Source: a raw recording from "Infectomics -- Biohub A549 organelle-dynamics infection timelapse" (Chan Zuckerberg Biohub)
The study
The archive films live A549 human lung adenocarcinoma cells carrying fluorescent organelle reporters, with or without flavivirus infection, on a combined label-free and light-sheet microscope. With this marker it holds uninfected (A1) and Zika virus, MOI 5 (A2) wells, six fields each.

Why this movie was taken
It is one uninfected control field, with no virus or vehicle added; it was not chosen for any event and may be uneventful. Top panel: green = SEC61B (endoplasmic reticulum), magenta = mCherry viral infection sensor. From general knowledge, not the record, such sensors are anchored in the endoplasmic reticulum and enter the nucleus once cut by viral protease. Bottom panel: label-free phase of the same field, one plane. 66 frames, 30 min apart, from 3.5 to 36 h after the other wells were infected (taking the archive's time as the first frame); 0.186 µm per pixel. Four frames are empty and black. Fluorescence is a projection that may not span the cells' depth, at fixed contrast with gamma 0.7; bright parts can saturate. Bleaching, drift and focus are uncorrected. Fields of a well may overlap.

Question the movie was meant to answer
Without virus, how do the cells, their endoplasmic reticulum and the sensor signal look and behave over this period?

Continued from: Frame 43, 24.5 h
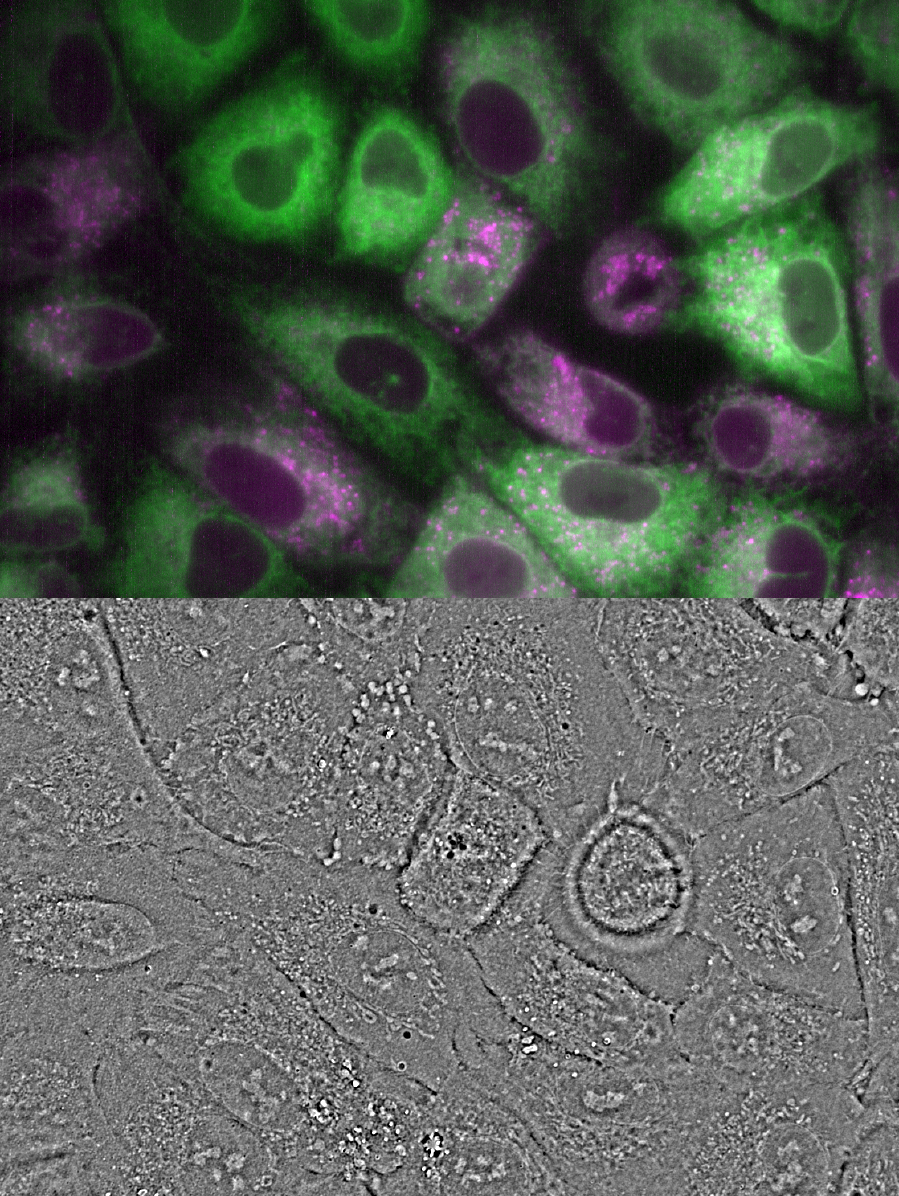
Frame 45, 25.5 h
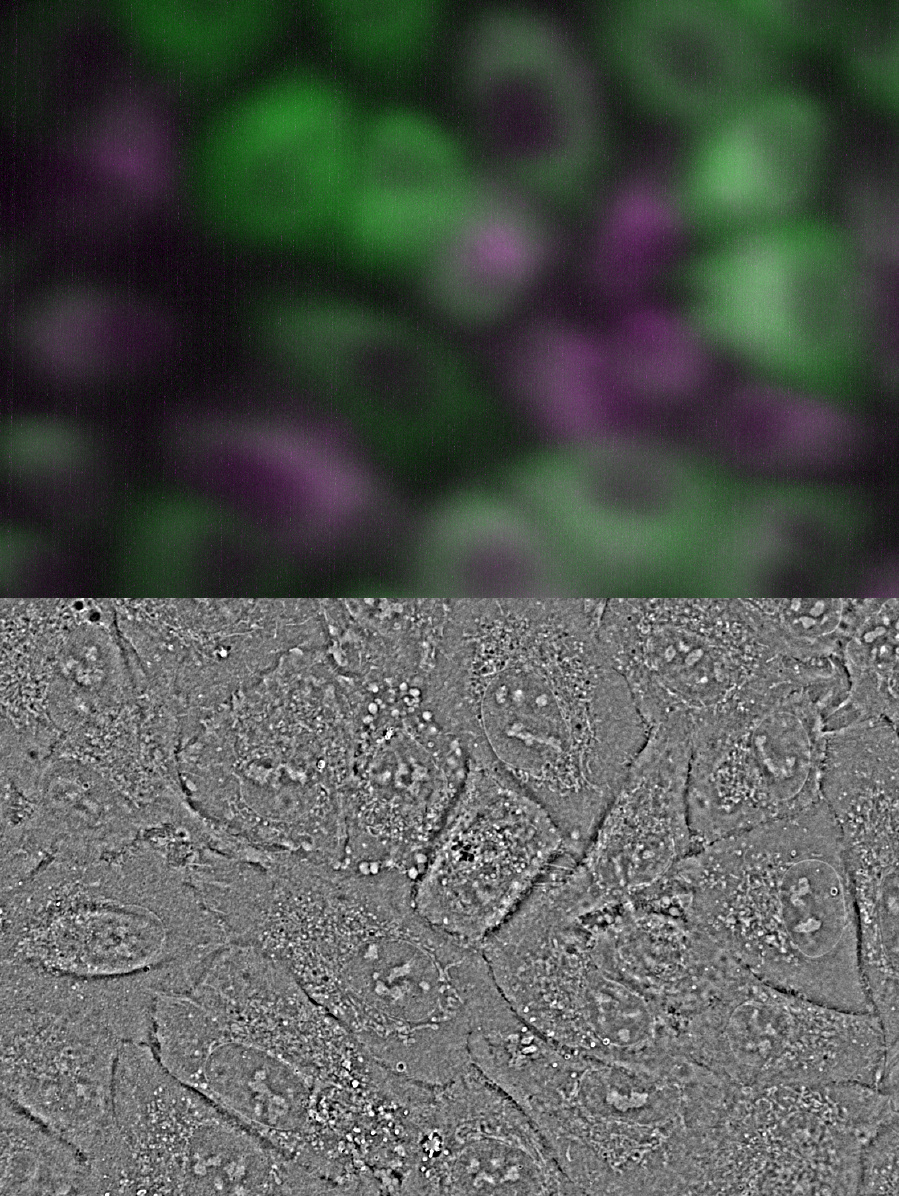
The dim-ER cell has completed division, confirming that the dark slit at 24.5 h was its metaphase plate: by 25.0 h two daughters lay on opposite sides of the plate's former position. The upper one was already wedge-shaped, with sensor puncta massed beside a small, ER-poor nuclear region near its sister, while the lower one was oval and still had a ruffled margin. By 25.5 h phase shows both flattened into the gap left by rounding, so re-spreading again takes about an hour, probably as restored adhesions and actin-driven protrusion replace mitotic cortical tension.

Both daughters inherited sensor. At 25.0 h the lower one's compact nuclear region already carried haze, which would fit early re-entry of soluble sensor, but overlying signal in such a thick cell could also explain it. The 25.5 h fluorescence is badly out of focus, so its diffuse sensor cannot be read as release, nor its smooth SEC61B as ER remodelling. Phase shows intact, nucleolus-bearing interphase cells elsewhere and no new mitotic rounding.

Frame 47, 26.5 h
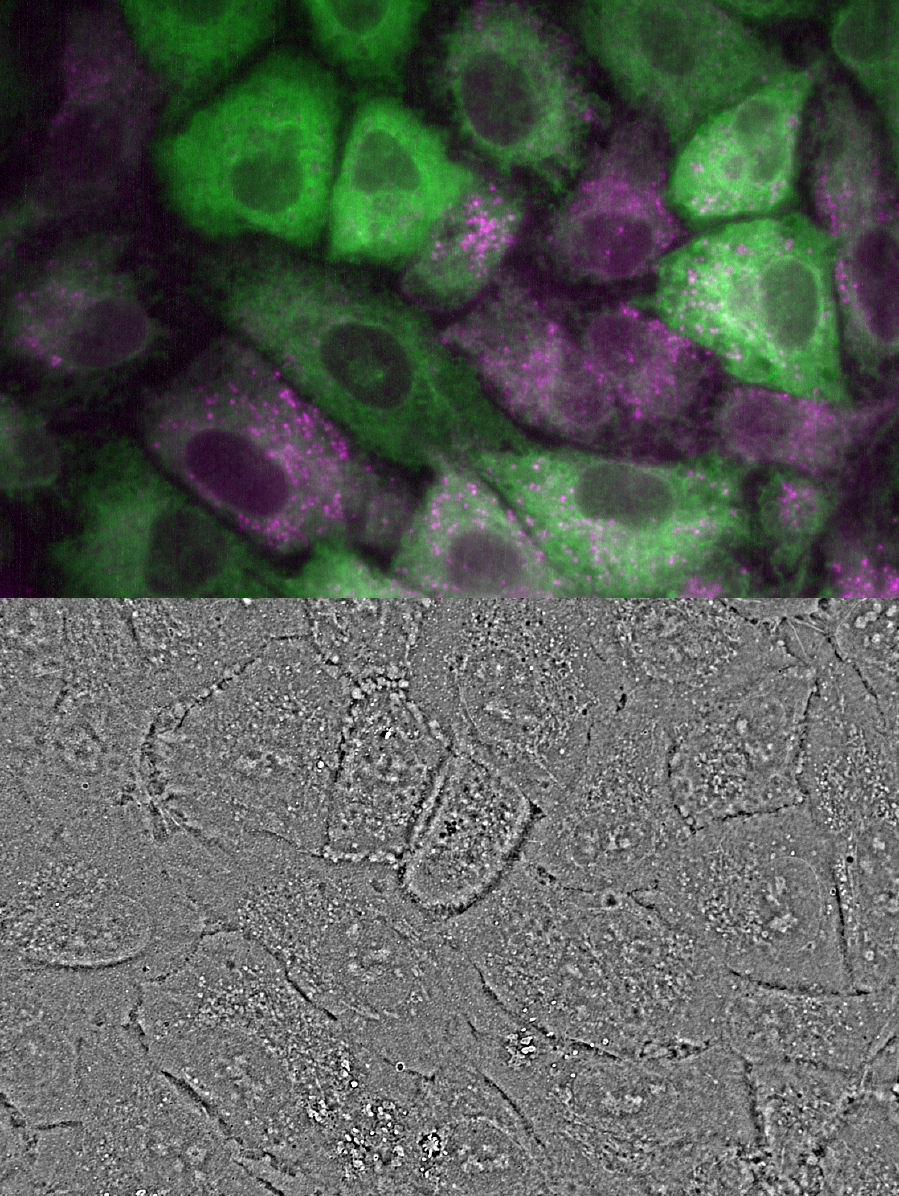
With focus restored, the 24.5 h mother's daughters are recognisably back in interphase. By 26.0 h the upper one has a broad, SEC61B-bordered nucleus with sensor puncta massed above it, while the lower one's nucleus emerges only by 26.5 h, probably as that daughter flattens. Both nuclei carry sensor haze roughly comparable to nearby cytoplasm, so this second lineage also fits post-mitotic re-entry of some soluble sensor without viral protease, although out-of-focus cytoplasm may add to it. ER meshwork and sensor puncta have reappeared across the sheet, so their loss at 25.5 h was optical.

At lower right, another cell, still spread in phase at 25.5 h, has contracted around a dark, ER-poor core by 26.0 h. By 26.5 h a small, puncta-rich body lies there, probably one daughter; its sister is not securely identified, so division remains unproven.

The compact punctate cell has smoothed into a capsule, losing its side retraction fibres, but keeps its clustered puncta without dividing.

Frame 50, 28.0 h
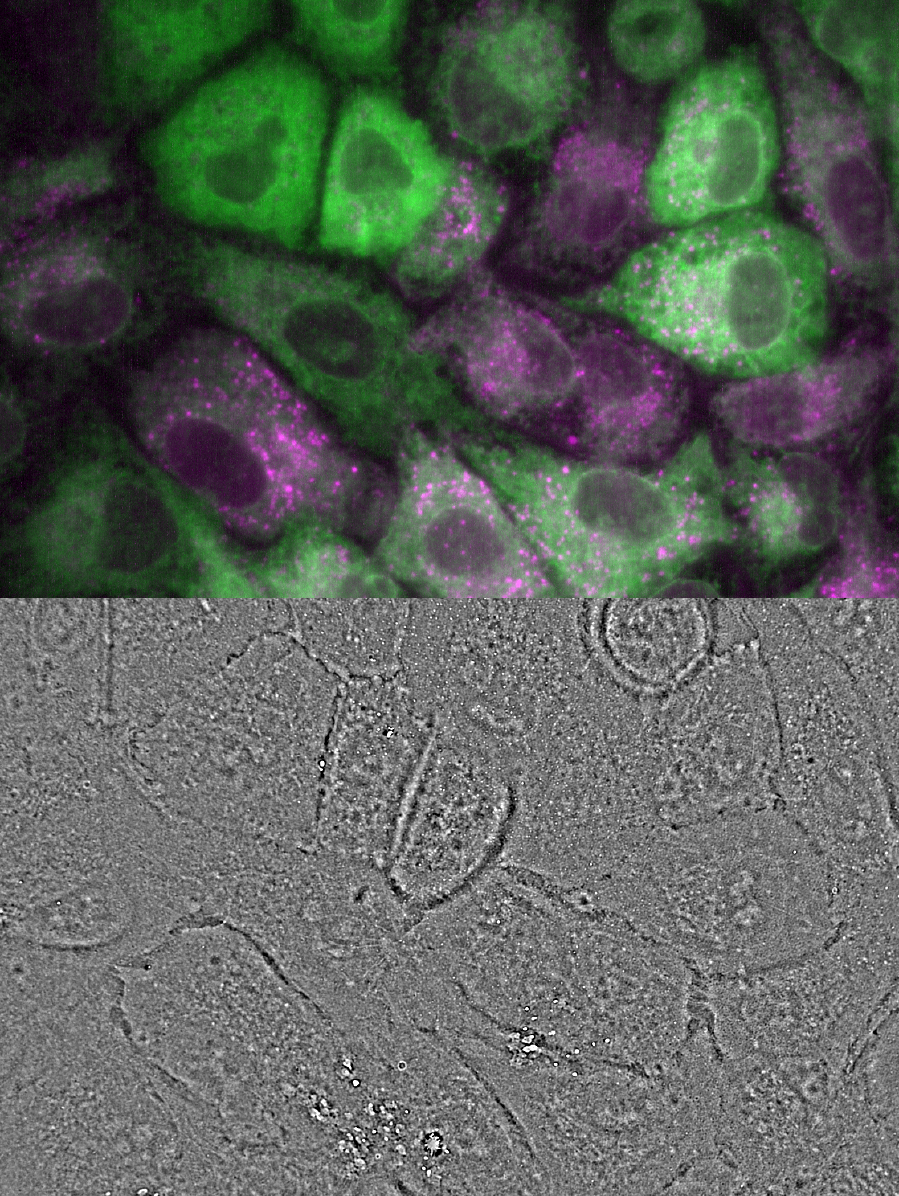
Mitosis starts in another cell, while the small cell at lower right rebuilds its interphase layout. The top cell above the bright-ER daughters was still spread at 27.5 h; by 28.0 h it is round in phase, with SEC61B ringing a dark, slit-like core, probably condensed chromosomes and spindle. Rounding therefore took under half an hour; division is not yet seen, and its weak sensor makes it a poor leak test.

At lower right, the small body left after contraction had a curved, SEC61B-rimmed nucleus by 27.0 h, wrapped around a dense patch of ER and puncta. The nucleus has since broadened as the cell flattens. This favours mitotic exit, and the patch probably marks the centrosome–Golgi region, but its sister remains unidentified.

The lower bright-ER daughter has withdrawn its lower corner, and the dim-ER cell beneath extends into that ground. The compact punctate cell still has not divided, and nuclear sensor haze shows no sustained rise.

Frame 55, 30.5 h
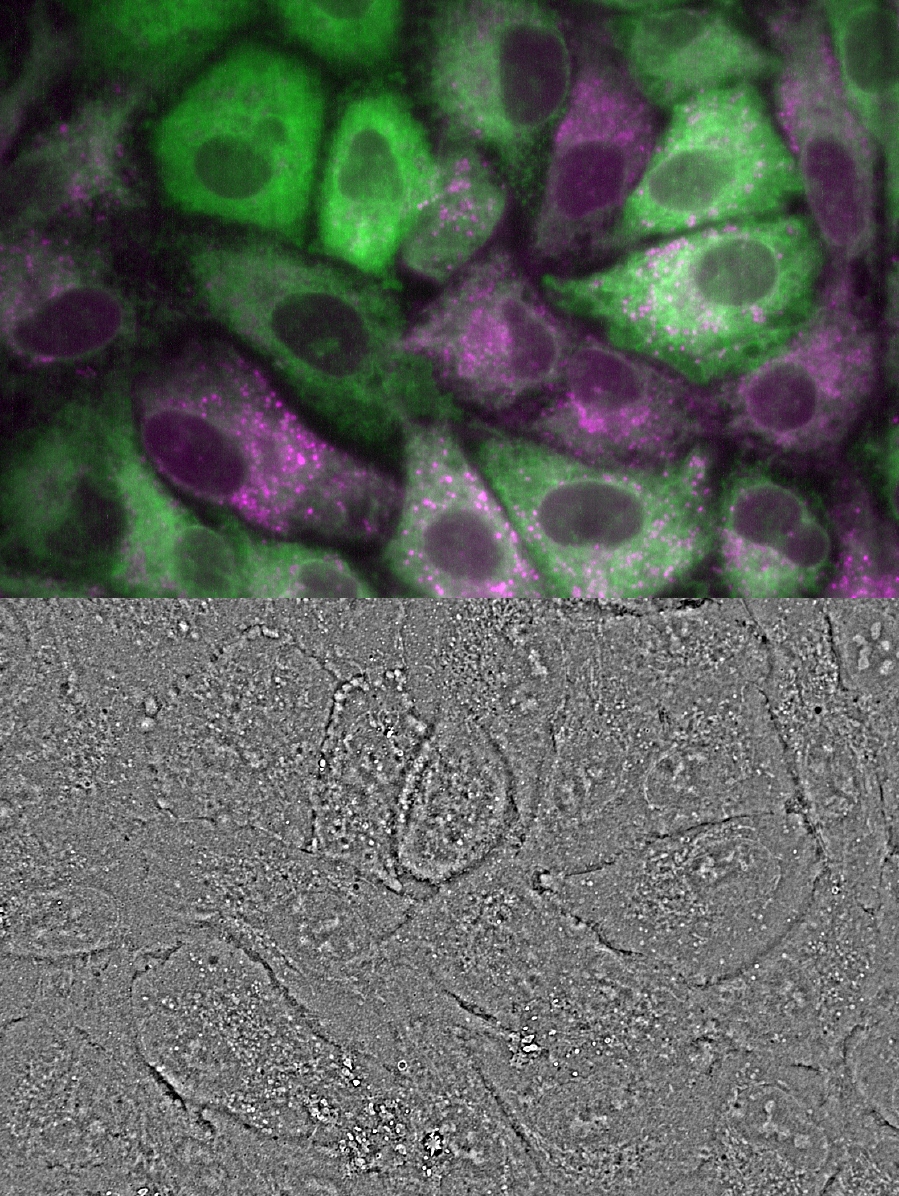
The top cell has completed mitosis. Round at 28.0 h, it was by 28.5 h a smaller, ragged-edged body around a dark slit, and by 29.0 h SEC61B bordered an oval nucleus in it, so its envelope was back within an hour of the rounded stage. A second body of similar ER brightness, cut by the field's edge, faces it across bare ground at 29.0 h and is probably its sister. The daughter had spread by 30.0 h and is a flat polygon by 30.5 h. As it re-spread, the upper bright-ER cell below drew down its top margin, possibly yielding to contact.

That cell's nucleus swung stepwise from upright to crosswise, and the lower bright-ER cell's nucleus turned likewise. Cytoskeletal forces probably rotate or reshape nuclei as cells change shape.

In the small lower-right cell, the nucleus was a simpler oval at 30.0 h but shows two SEC61B-outlined lobes at 30.5 h, most likely post-mitotic folding, though binucleation is possible.

Several sensor-bearing nuclei look clearer, but their outlines also sharpened and puncta or ER moved aside. In the dim-ER cell beside the bright pair, nuclear sensor above background does not rise, which argues against release. The compact punctate cell has not divided.

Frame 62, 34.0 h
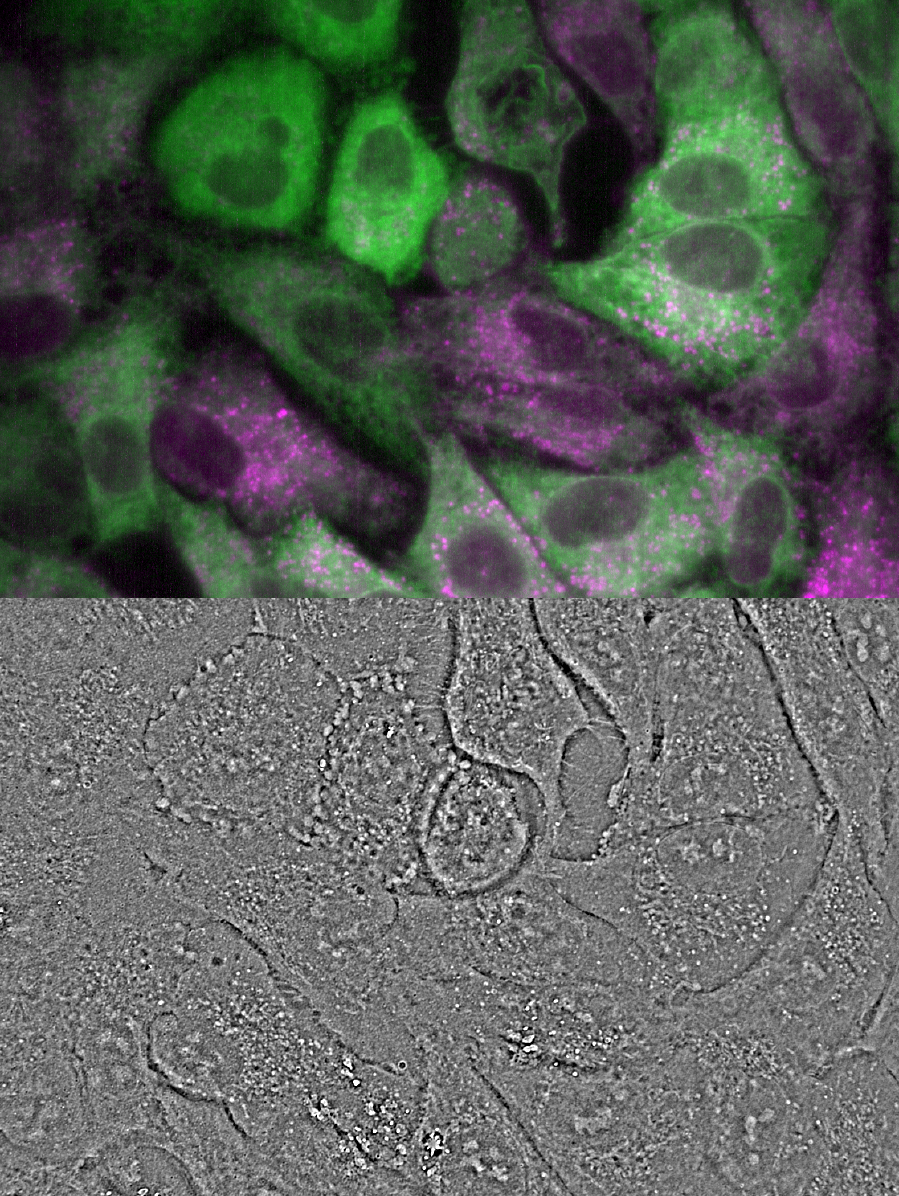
Another cell is entering mitosis at top centre. By 33.5 h it had crept down into ground left by a retreating sensor-rich neighbour, behind a lacy ER margin, and it still had a smooth oval nucleus. By 34.0 h it has contracted abruptly, exposing bare substrate and keeping a tapered tail. SEC61B strands now cross an irregular dark area where the nucleus was, probably ER around condensing chromosomes as the envelope opens. Rounding is incomplete and division unseen.

The compact punctate cell beside it has gone from teardrop to near-sphere, and its puncta, clustered at 30.5 h, had scattered by 33.0 h. It shows no dark chromosome core, so late mitotic entry and loss of adhesion both remain possible.

Below them, two sensor-rich cells have elongated side by side, the lower nucleus narrowing with its cell. The small lower-right cell's nucleus has turned upright; its lobes now look continuous, favouring one folded nucleus over binucleation. Nuclear sensor haze shows no sustained rise.

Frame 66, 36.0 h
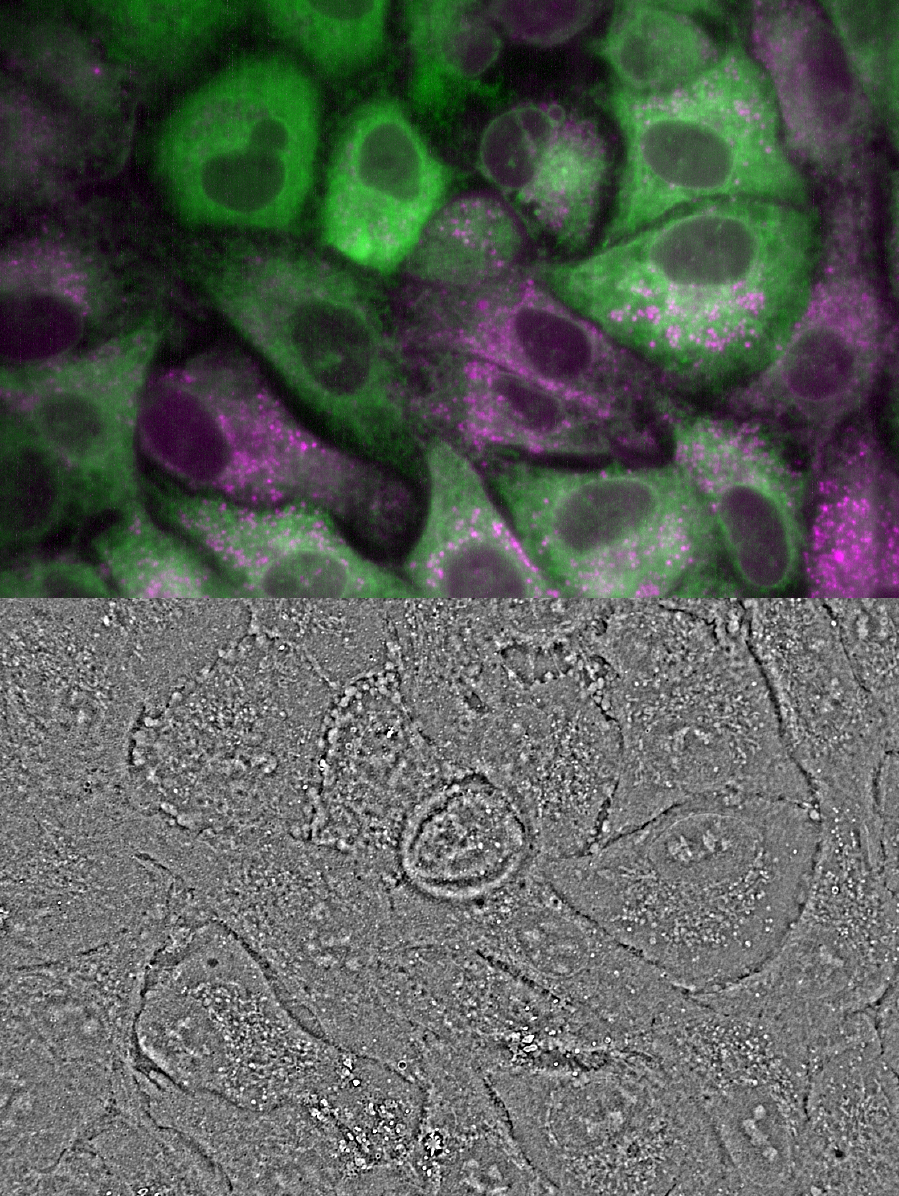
The top-centre cell has completed mitosis, confirming the entry suspected at 34.0 h. A dark, plate-like slit stood in it by 34.5 h, and by 35.0 h a ragged, ruffling daughter was spreading onto the bare substrate. By 35.5 h this daughter's ER radiated from a bright centre beside its nucleus, probably along microtubules from the centrosome. By 36.0 h SEC61B outlines the nucleus and crosses it as lines, probably young envelope folds. A separate SEC61B-ringed body about 3 µm wide beside it could be a micronucleus or a swollen vesicle; no DNA label can tell. The small nucleus above is probably its sister's.

The compact punctate cell remains round and refractile, with no plate or division in two hours. Late mitosis is now less likely than weakened adhesion, although blebbing or fragmentation is absent.

The small lower-right cell's nucleus has smoothed into one oval, supporting a folded nucleus over binucleation. In the lower bright-ER cell, puncta gather below the nucleus.

Nuclear sensor haze ends without a sustained rise: uninfected cells divide, crawl and refold nuclei while most of their sensor stays in the cytoplasm, as a diffuse signal with bright puncta that hold less than a tenth of it.

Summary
These A549 cells form a motile, proliferating sheet in which each cell reshapes its endoplasmic reticulum (ER) as it crawls and divides. In interphase, SEC61B-bearing ER is dense around the nucleus, rims the envelope and thins toward the margin. Most sensor is a diffuse cytoplasmic signal that partly follows the ER meshwork. Bright puncta, probably lysosomes, hold only about a tenth of it and gather and scatter repeatedly.

About a dozen cells entered or completed mitosis, some only probably. Clear divisions completed by 4.0, 9.5, 14.0, 21.0, 21.5 and 25.0 h, and by 35.0 h at top centre. Cells rounded on retraction fibres, with ER around a dark chromosome and spindle region. Most daughters re-spread and regained a SEC61B-lined nucleus within roughly one to two hours, probably as adhesion and protrusion replaced mitotic cortical tension.

Between divisions, neighbours traded ground by protrusion and retraction, and several nuclei folded and smoothed without dividing. One compact, punctate cell never visibly divided and ended nearly spherical.

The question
The movie answers this largely. Without virus, the ER remains a perinuclear network with clear envelopes, apart from mitotic reorganisation (3.5, 8.5, 16.5 and 36.0 h). Sensor stays mostly cytoplasmic. Nuclear haze, present from 3.5 h, shows no sustained rise above background in the nuclei followed. It returned after division at about its earlier level (20.0–23.0 and 23.5–26.5 h).

In most nuclei sampled here, sensor was about 0.4 to 1 times as bright as in the surrounding cytoplasm. For comparison, strongly switched nuclei in one Zika-infected field of this plate reached about 2.6 times by 15.5 h and about 4 times or more from 20.5 h, while other nuclei there stayed at this field's level. Weak nuclear signal alone therefore cannot indicate infection, but a several-fold nuclear excess did not occur here.

Field-wide shifts in the sensor's background at 9.5, 18.5 and 34.0 h must be removed before haze is compared. Reporter levels differ between cells, the 5.0 h frame is empty and the 25.5 h fluorescence is unusable. A few hand-picked nuclei set no detection threshold.

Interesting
1. Reversible nuclear lobing: the upper-left cell was bilobed before its 9 h division, and its lower daughter changed lobe number repeatedly from 13.5 h; a lobed nucleus is still there at 36.0 h. Two other nuclei carried SEC61B-lined folds shortly before rounding (13.0 and 24.5–25.0 h), so some folds may be premitotic, but others smoothed without division. In another epithelial line, nuclear wrinkles become commoner with crowding (PMC13650492). A soft or excess envelope is possible. Folding is fairly certain, inheritance is not. Test with lamin and DNA labels in 3D, lineage tracking and actomyosin inhibition.

2. Virus-independent nuclear sensor: haze vanished at mitosis, a probable metaphase plate was darker in sensor at 24.5 h than the nucleus before it, and daughter nuclei regained haze. Dim-ER nuclei keep far more sensor than SEC61B relative to their cytoplasm (about 0.8 against 0.3–0.4 at 23.0 h), so out-of-focus ER alone is an unlikely source. A soluble, non-chromatin-bound pool may re-enter nuclei. Confidence is moderate; autofluorescence and soluble sensor above the nucleus remain possible. Test with confocal nuclear-to-cytoplasmic ratios, an uncleavable sensor and fragment blots.

3. Rounding without division: the compact punctate cell rounded by 34.0 h and stayed round to 36.0 h, with no visible plate or blebbing. It may be losing adhesion, be stressed or be slow to enter mitosis. The persistence is certain, the cause unknown. Test with longer imaging, DNA and cell-cycle reporters, adhesion markers and caspase or viability dyes.

